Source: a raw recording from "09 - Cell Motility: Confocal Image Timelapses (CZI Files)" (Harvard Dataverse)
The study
Live cells carrying a constitutive red reporter were imaged hourly in hydrogels (3D culture inferred) to track motility. Species, cell type and gel composition are not stated. Conditions are Control, Stiff and CondMed (inferred: untreated, gel stiffening, conditioned medium), each with three gels and three fields per gel, in four sessions.

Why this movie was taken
It is one routine recording of that collection: CondMed, gel 1, field 2, not chosen for any event. Both panels show the same 639 µm field (10x/0.30; 1.07 µm per pixel). Left, grey: red reporter, maximum projection of 27 planes (nominal step 5.67 µm), so depth is lost. Right: the same signal in red over brightfield from the middle plane only, which the authors used to track gel drift. Nine frames, 1 h apart, are labelled hours 37-45; file clocks suggest about 2 h later. Hour 0, treatment timing and dose are unknown. Contrast is fixed within the movie, and the brightest parts saturate. Drift is uncorrected: motion shared by the whole field is gel or stage drift, and cells can brighten or fade by entering or leaving the imaged depth. Lack of red does not mean lack of reporter. Large round outlines are unidentified.

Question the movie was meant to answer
Do the cells move or change shape within the gel over these 8 h, beyond any drift of the field?

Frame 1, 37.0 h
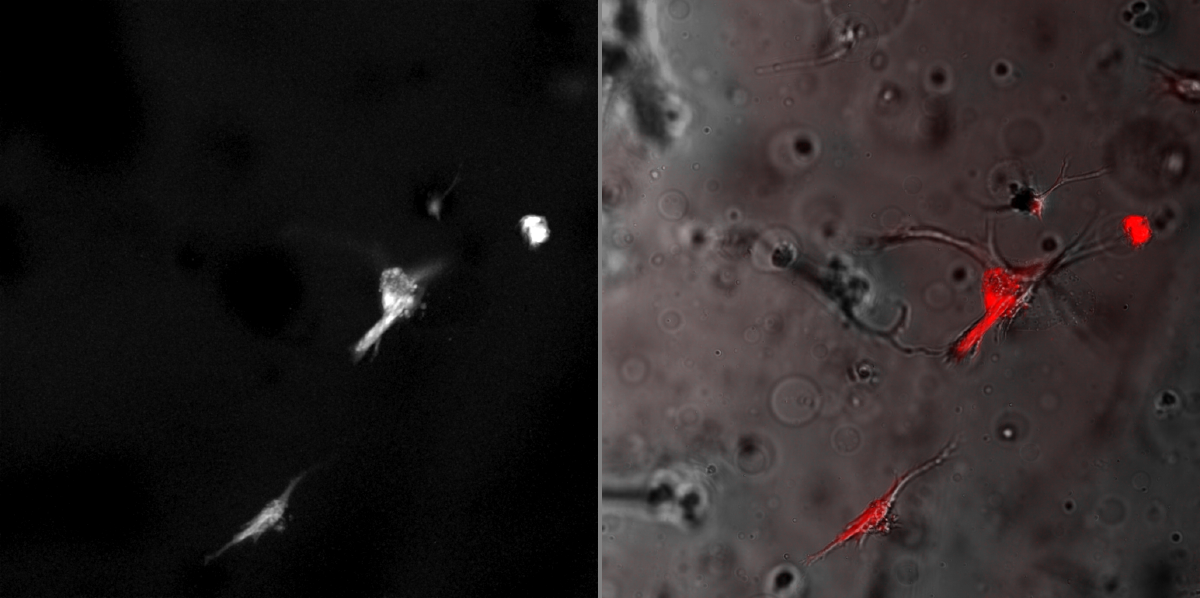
Single cells are living inside a hydrogel, and the question is whether they crawl or reshape there during exposure to what is probably conditioned medium. In other 3D cultures, cells move by pushing out actin-driven protrusions, gripping the matrix through adhesions and pulling the body forward with actomyosin. A dense mesh can hold the nucleus back, depending on the size and rigidity of the nucleus (PMC6627020), so protrusion need not mean migration. The constitutive reporter marks cell bodies here; its brightness reflects expression, cell thickness and depth rather than activity.

At 37 h several cells are already spread and polarised. The central cell (or closely packed cells; the projection cannot separate them) has a thick trunk, and brightfield shows long, branching processes around it in which the reporter is faint or absent, either because they hold little cytoplasm or because they lie at the edge of the imaged depth. The lower cell is a spindle about 220 µm long from tip to tip in brightfield, with reporter clear along only about 140 µm of it and a thin extension at each end. Such shapes imply adhesion and cytoskeletal tension, and resemble mesenchymal cells, though the type is unknown. By contrast, a compact, very bright cell about 30 µm across has no clear protrusions of its own; it could be unspread, rounding for division or dying. One frame cannot show whether any cell is moving.

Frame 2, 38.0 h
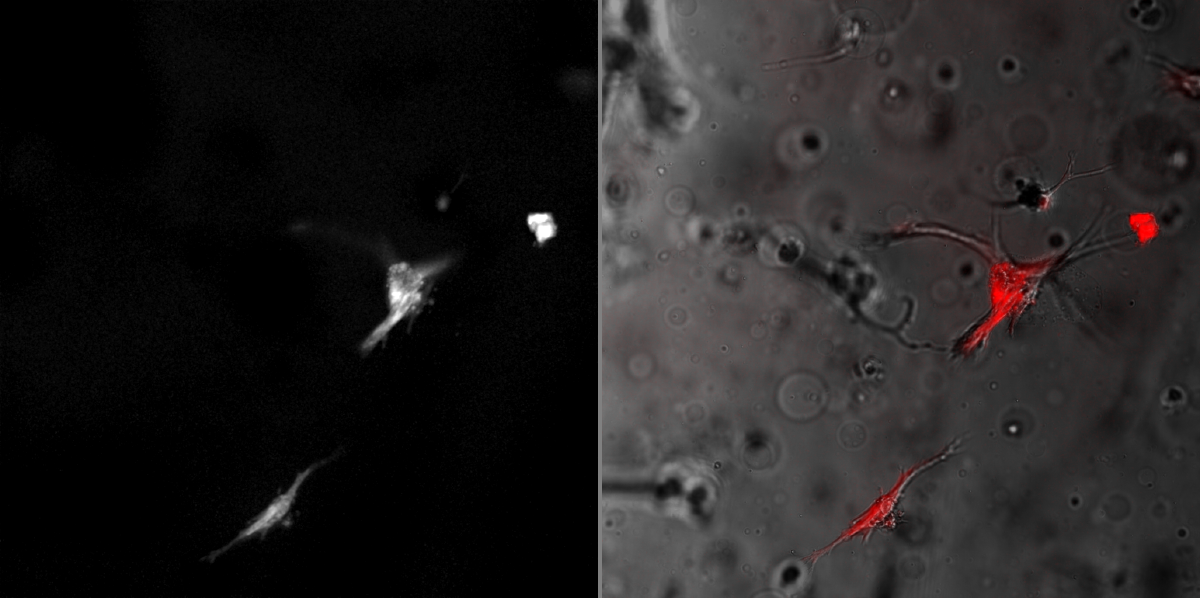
The cells stay anchored and polarised over this hour, with no clear migration. Cell bodies and unlabelled landmarks in the gel shift together by roughly 8 µm, so the gel or stage carried them. The central cell keeps its trunk and branches, which suggests its adhesions and cytoskeletal tension are in balance.

Reporter now shows along the central cell's long curved arm and farther up the lower spindle's upper process, but brightfield already showed both at 37 h. Cytoplasm may have flowed into them. A change in imaged depth is more likely, since the small upper cell dims at the same time and small unlabelled bodies in the gel change focus. Reporter also reaches about 10 µm farther into the spindle's lower tip. Brightfield already outlined fine fibres there, so this is no clear sign that the tip advanced.

The compact bright cell looks slightly more angular, without dividing, spreading or fragmenting.

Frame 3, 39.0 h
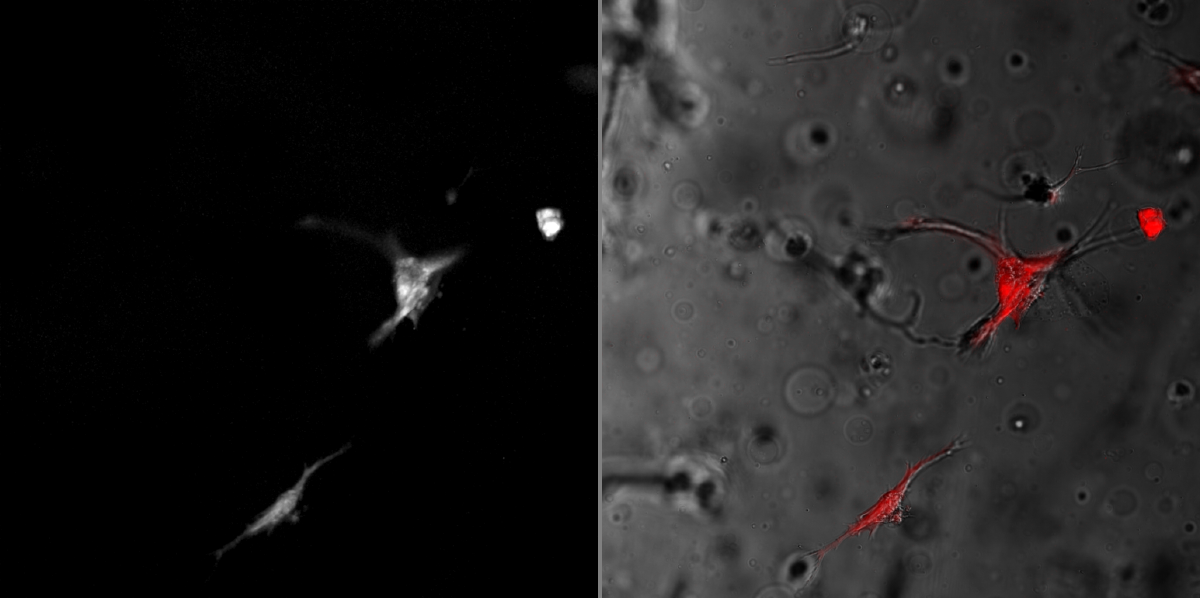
The cells still hold their positions in the gel: cell bodies and unlabelled landmarks move together by about 9–10 µm, leaving no clear migration. Under the central cell's trunk, reporter that traced a thin spike now fills a broader, pointed web about 10–15 µm long. This could be a small actin-driven protrusion filling with cytoplasm. Brightfield already outlined a spike at this place and the tip is no farther out, so coming into the imaged depth explains it at least as well. Reporter also brightens in the upper arms as the lower trunk tip fades, which fits a tilt or depth change at least as well as cytoplasm moving between arms.

The spindle's forked lower tip follows the gel. Fine fibres now show beyond the fork along the flank of its round neighbour, with a trace of reporter. They may be thin protrusions growing along that body, or fibres that have come into focus.

The compact cell pulls into a smoother outline, with darker seams separating bright lobes. These might be packed blebs, or several tightly packed cells; nothing has separated, so neither division nor death is shown.

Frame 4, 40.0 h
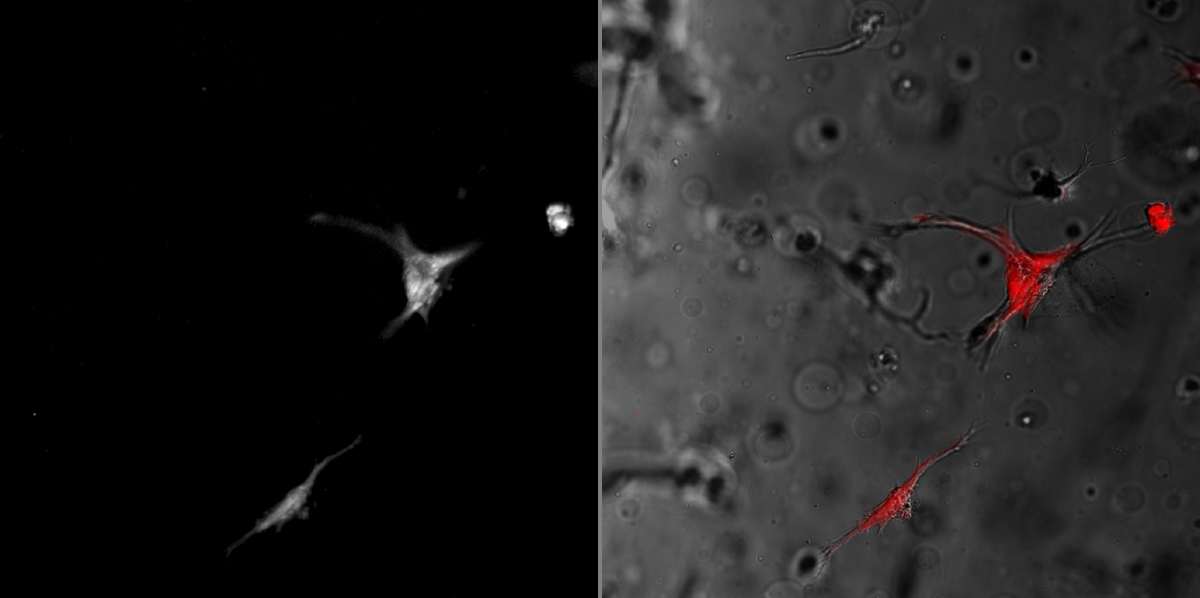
The cells remain anchored: bodies and gel landmarks shift together by about 11 µm, so this hour again shows drift without clear migration. The web under the central cell's trunk keeps its pointed shape and its place relative to the gel. Lasting two frames makes it more credible as a real edge held under tension, perhaps by an adhesion at its tip, though it is not visibly advancing. Small round knobs along the trunk's flank also persist; they could be blebs or vesicles.

Reporter grows clearer in the central cell's curved arm while the small upper cell fades further, repeating the earlier pattern. A continuing shift in sampled depth explains both more simply than cytoplasm entering the arm.

The compact cell rearranges its bright lobes into a rounder lower mass beneath a cap, and its outline becomes knobbier. Cortical blebbing or several packed cells could look like this. It stays beside the end of a central-cell process, but contact is unproven, and it neither separates nor spreads.

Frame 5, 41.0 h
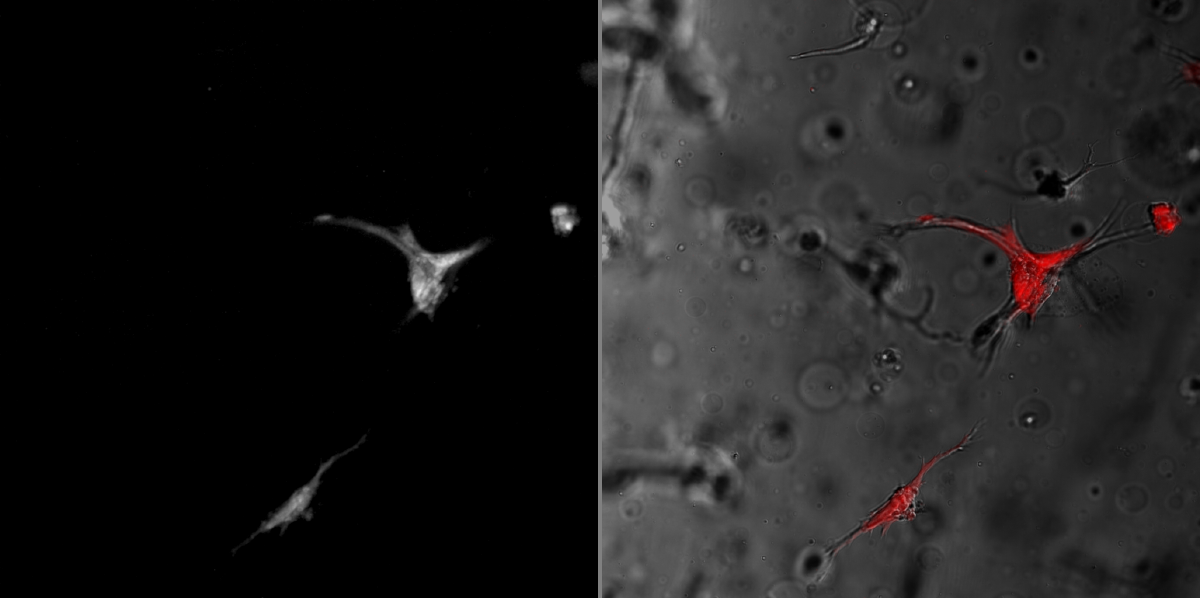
The cells remain anchored: the spindle, compact cell and gel landmarks shift together by roughly 5 µm, a smaller step than last hour and still no clear migration. The web under the central cell's trunk dims and looks blunter, but its tip stays within a few micrometres of its place relative to the body, and brightfield still shows a dark spike there. The edge is therefore probably still held out rather than pulled in by actomyosin; the reporter in it is simply becoming harder to see.

Depth is the simplest explanation, because the neighbouring lower trunk tip fades while the curved arm and a spur at its base sharpen. Brightfield already showed that spur, so it is not a new protrusion, and the faded trunk tip also keeps its brightfield outline. The small upper cell has almost lost visible reporter yet keeps its branched brightfield outline, which again favours a depth shift over cell loss.

The compact cell dims but keeps its cap and knobby lower mass. That argues against reading the dimming alone as death; it shows no division or spreading.

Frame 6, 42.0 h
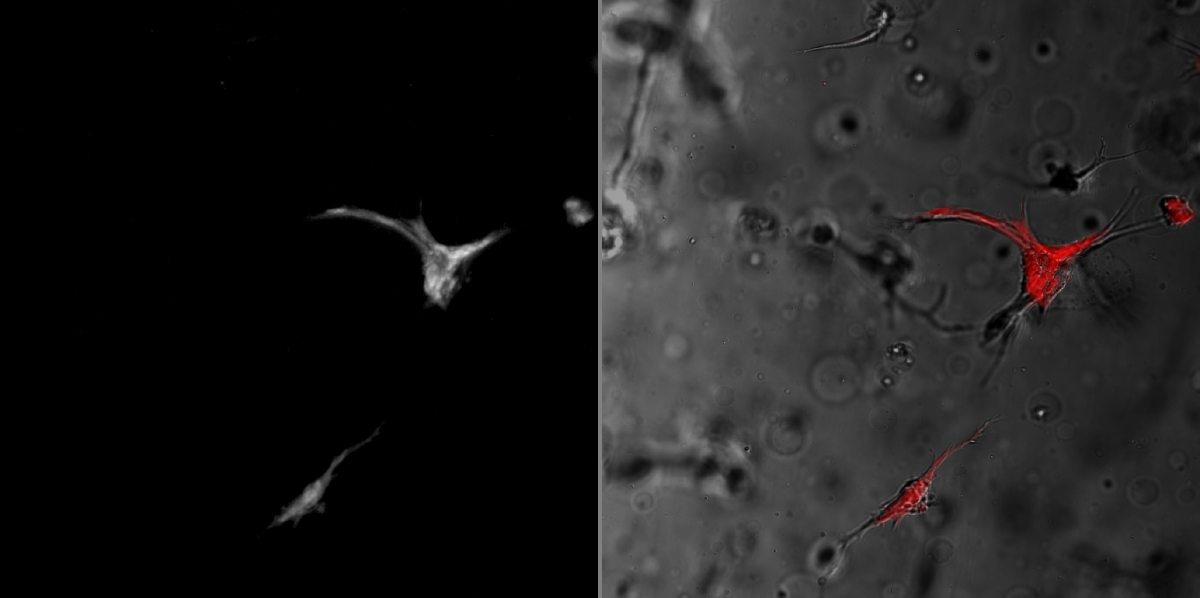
The cells stay anchored while the gel makes its largest hourly step so far, about 15 µm. The compact cell, the central body and the spindle's body all follow it; the spindle and its round neighbour move together to within about 1 µm, so the spindle is not translocating.

Reporter fades from the spindle's lower process and shows slightly farther up the opposite one. That could be cytoplasm moving forward or rear retraction, yet brightfield still shows the lower process reaching its round neighbour, so the process has not been withdrawn. The central cell's lower trunk tip also fades as its upper spur gains a visible thread already present in brightfield, and faint reporter appears in the process of the cell near the upper field edge. A continuing tilt or depth shift explains all three better, and small bodies in the gel keep passing through focus.

The compact cell dims and softens, but its upper cap and lower mass remain as two lobes, without separating or spreading.

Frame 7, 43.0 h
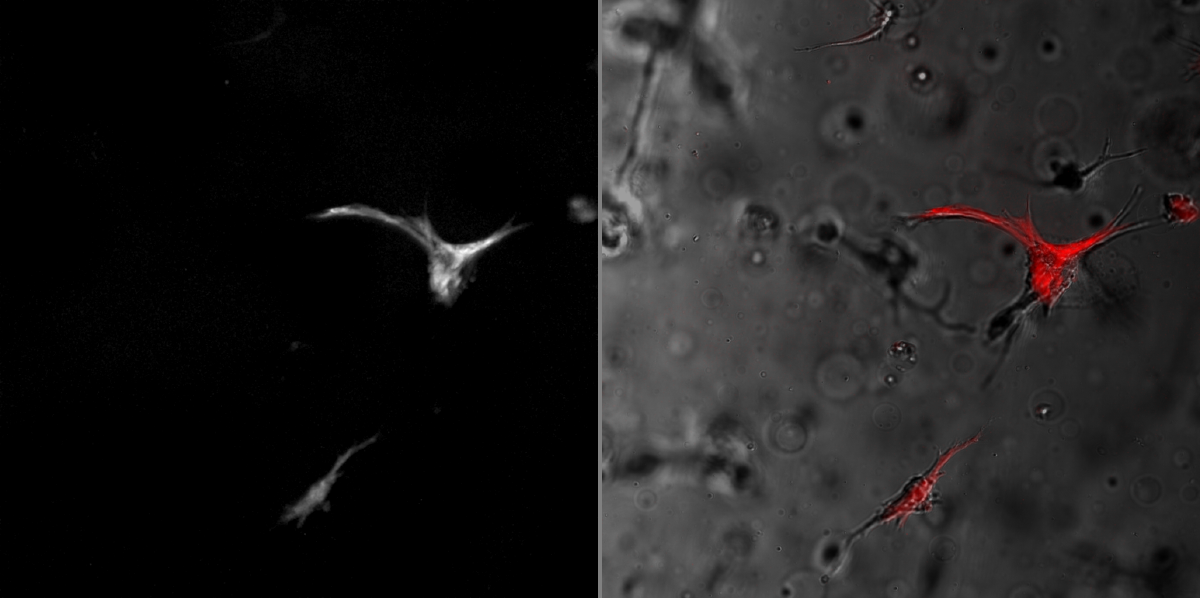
The spindle cell keeps its upper process, although less of it now carries visible reporter. The gel moves about 5 µm, and relative to it the reporter ends roughly 15 µm closer to the body. Brightfield still traces a thin, beaded thread some 35 µm beyond the bend in the process, ending within about 10 µm of where it ended at 42 h. Withdrawal of the whole process after an adhesion failed would have removed that thread. At most the tip has thinned or shortened slightly, and loss of focus explains its faintness as well. The body moves with the gel, so the cell has not migrated.

The central cell stays anchored. Its upper arm now shows reporter in a fork that brightfield already outlined. Near the upper field edge, a cell's process carries more reporter and comes into sharper focus, but brightfield showed it about as long at 37-39 h, so this is not outgrowth. The depth shift probably continues.

The compact cell dims and its lobes blur, partly cut off by the field edge, so its fate remains unresolved.

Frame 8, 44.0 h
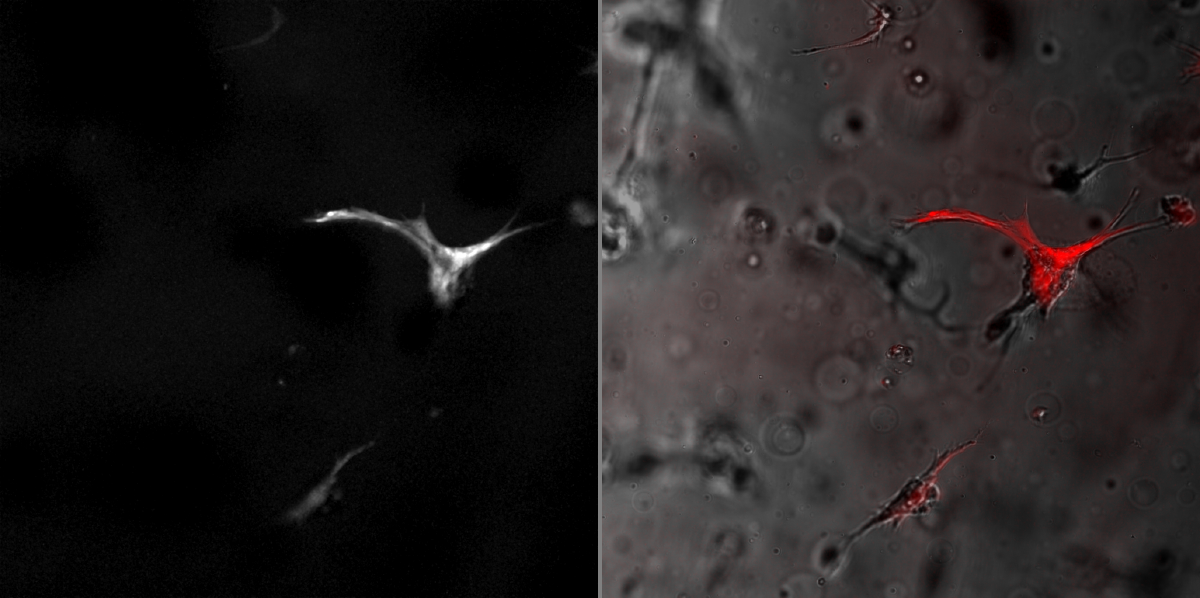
The spindle cell raises a rounded bulge on its flank, the clearest shape change so far. The bulge is roughly 10-15 µm across and carries faint reporter. An hour earlier there were only small spikes and knobs at this place. It could be a bleb, where cortical tension drives cytoplasm against weakly attached membrane; a neighbouring body coming into focus is less likely but possible. The spindle's upper process is unchanged: its thin brightfield thread still runs beyond the reporter-filled part, and the lower process still reaches its round neighbour. The gel reverses, slipping back about 3 µm, and the cell goes with it, so it has not migrated.

The central cell also stays anchored. Reporter shows roughly 20-25 µm farther along its arm toward the compact cell, but brightfield already outlined that process, so this is not outgrowth. Small bodies in the gel keep changing focus in the same sense, so the sampled depth is still shifting even though the sideways drift has reversed. The compact cell dims further but stays lobed, its fate unresolved.

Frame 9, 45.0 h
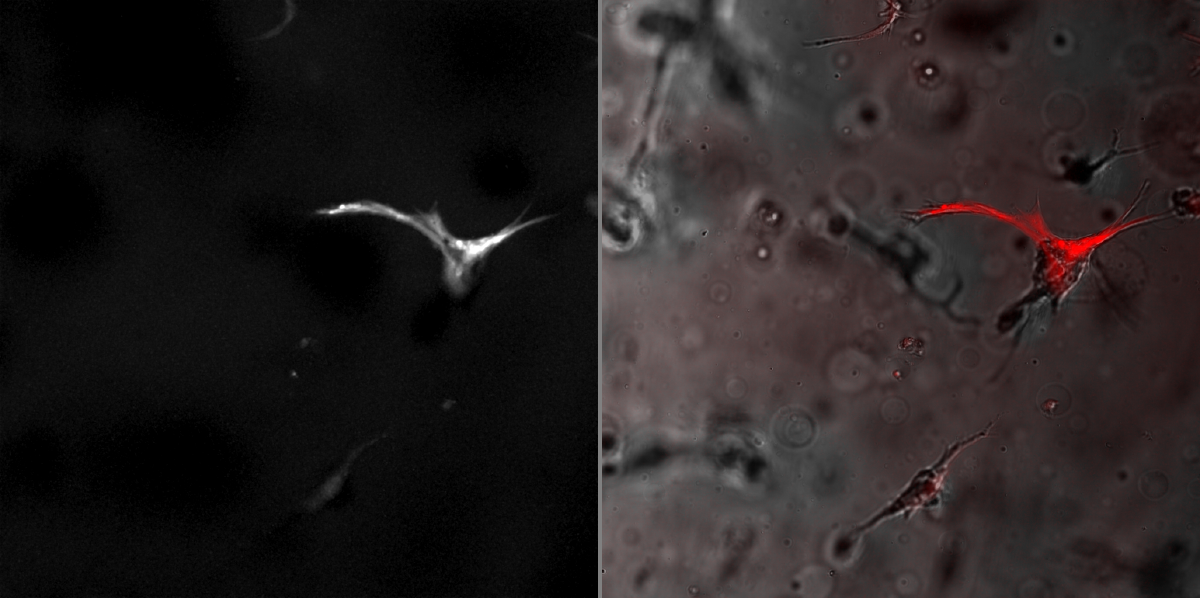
The cells stay anchored while the gel resumes its earlier direction with a step of about 15 µm, matching its largest earlier one, and the central body, the spindle and unlabelled landmarks are carried together. The spindle cell's reporter dims sharply, yet brightfield still shows its body, its lower process reaching the round neighbour, and its thin upper thread close to where drift predicts. That persistence argues against cell loss and against withdrawal of either process. The flank bulge no longer stands out. If it was a bleb, it has had ample time to go, since blebs in other cells are drawn back in one to two minutes (PMC4632591); a body now out of focus would look similar.

The central cell keeps its arms under apparently steady tension. Its lower trunk blurs while the upper arms stay sharp, probably because the sampled depth is still changing. The compact cell is now mostly outside the field, so its fate stays unknown.

Over these 8 h, the clear displacement is drift. The spindle's transient flank bulge at 44 h is the best candidate for genuine shape change, and no cell convincingly migrates.

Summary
Branched and spindle-shaped cells hold fixed positions in the gel. Such shapes imply adhesions balanced against actomyosin tension, as in other 3D cultures, though no adhesion or force was measured here. From 37 to 45 h, cell bodies and unlabelled landmarks drift together by roughly 65 µm net, with a brief reversal of about 3 µm at 43-44 h.

The central cell keeps its main arms throughout. Reporter spreads into its curved arm by 39-41 h and fades from its lower trunk, but brightfield already outlined these parts, so a changing sampled depth explains this better than outgrowth. The same holds for its small web at 39-41 h, whose brightfield spike outlasts the reporter. The spindle's upper process loses reporter near its tip at 43 h, but a thin brightfield thread still runs beyond it to 45 h, so the process is not clearly withdrawn. The spindle shows a rounded flank bulge at 44 h only. The compact bright cell rearranges its lobes, dims and largely leaves the field, fate unknown.

The depth shift is real: small unlabelled bodies in the gel pass through focus in one direction from 37 to 45 h. Diffuse background is not evidence for it, being high at both ends here and in other fields.

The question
The movie answers this partly. For the cells that can be followed, no body convincingly moves beyond drift: from 37 to 45 h the spindle, its round neighbour and gel landmarks travel together within about 5-10 µm. Slower movement, or movement in depth, cannot be excluded. Shape change is small and uncertain. The best candidate is the spindle's bulge, roughly 10-15 µm across, seen in reporter and brightfield at 44 h but not at 43 or 45 h. Its upper thread may end 5-10 µm shorter after 42 h, near what the focus change could produce. One field without control or stiff gels says nothing about any effect of conditioned medium.

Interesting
1. The spindle may bleb at 44 h without moving or losing either process, as if its cortex gave way locally while its adhesions held. Moderate to low confidence, from one frame. Blebs in other cells retract in one to two minutes (PMC4632591), so hourly frames would miss most of them. Imaging every few seconds with membrane and actin reporters, and myosin inhibition, would test it.

2. Processes end at neighbours: the spindle's lower process stays beside a round body, with fine fibres visible along its flank from 39 h, and a central-cell arm ends beside the compact cell. By contrast, an unlabelled neighbour's wavy process meets the central trunk at 37 h but seems separated by 43-45 h, when both ends are also blurred. This could mean selective cell contacts. The proximity is clear, but contact and detachment are low confidence. Membrane dyes, junction staining and higher-resolution 3D imaging would tell.

3. Small clustered bodies below the central cell, already present in brightfield, show faint red by 43-45 h. They could be reporter-carrying cell fragments, bodies taking up reporter, or autofluorescent debris. They sharpen in brightfield over the same period, so entering the imaged depth is the simplest reason for their appearing then. Low confidence. Spectral imaging, viability and caspase dyes, and reporter-free gels would separate these.

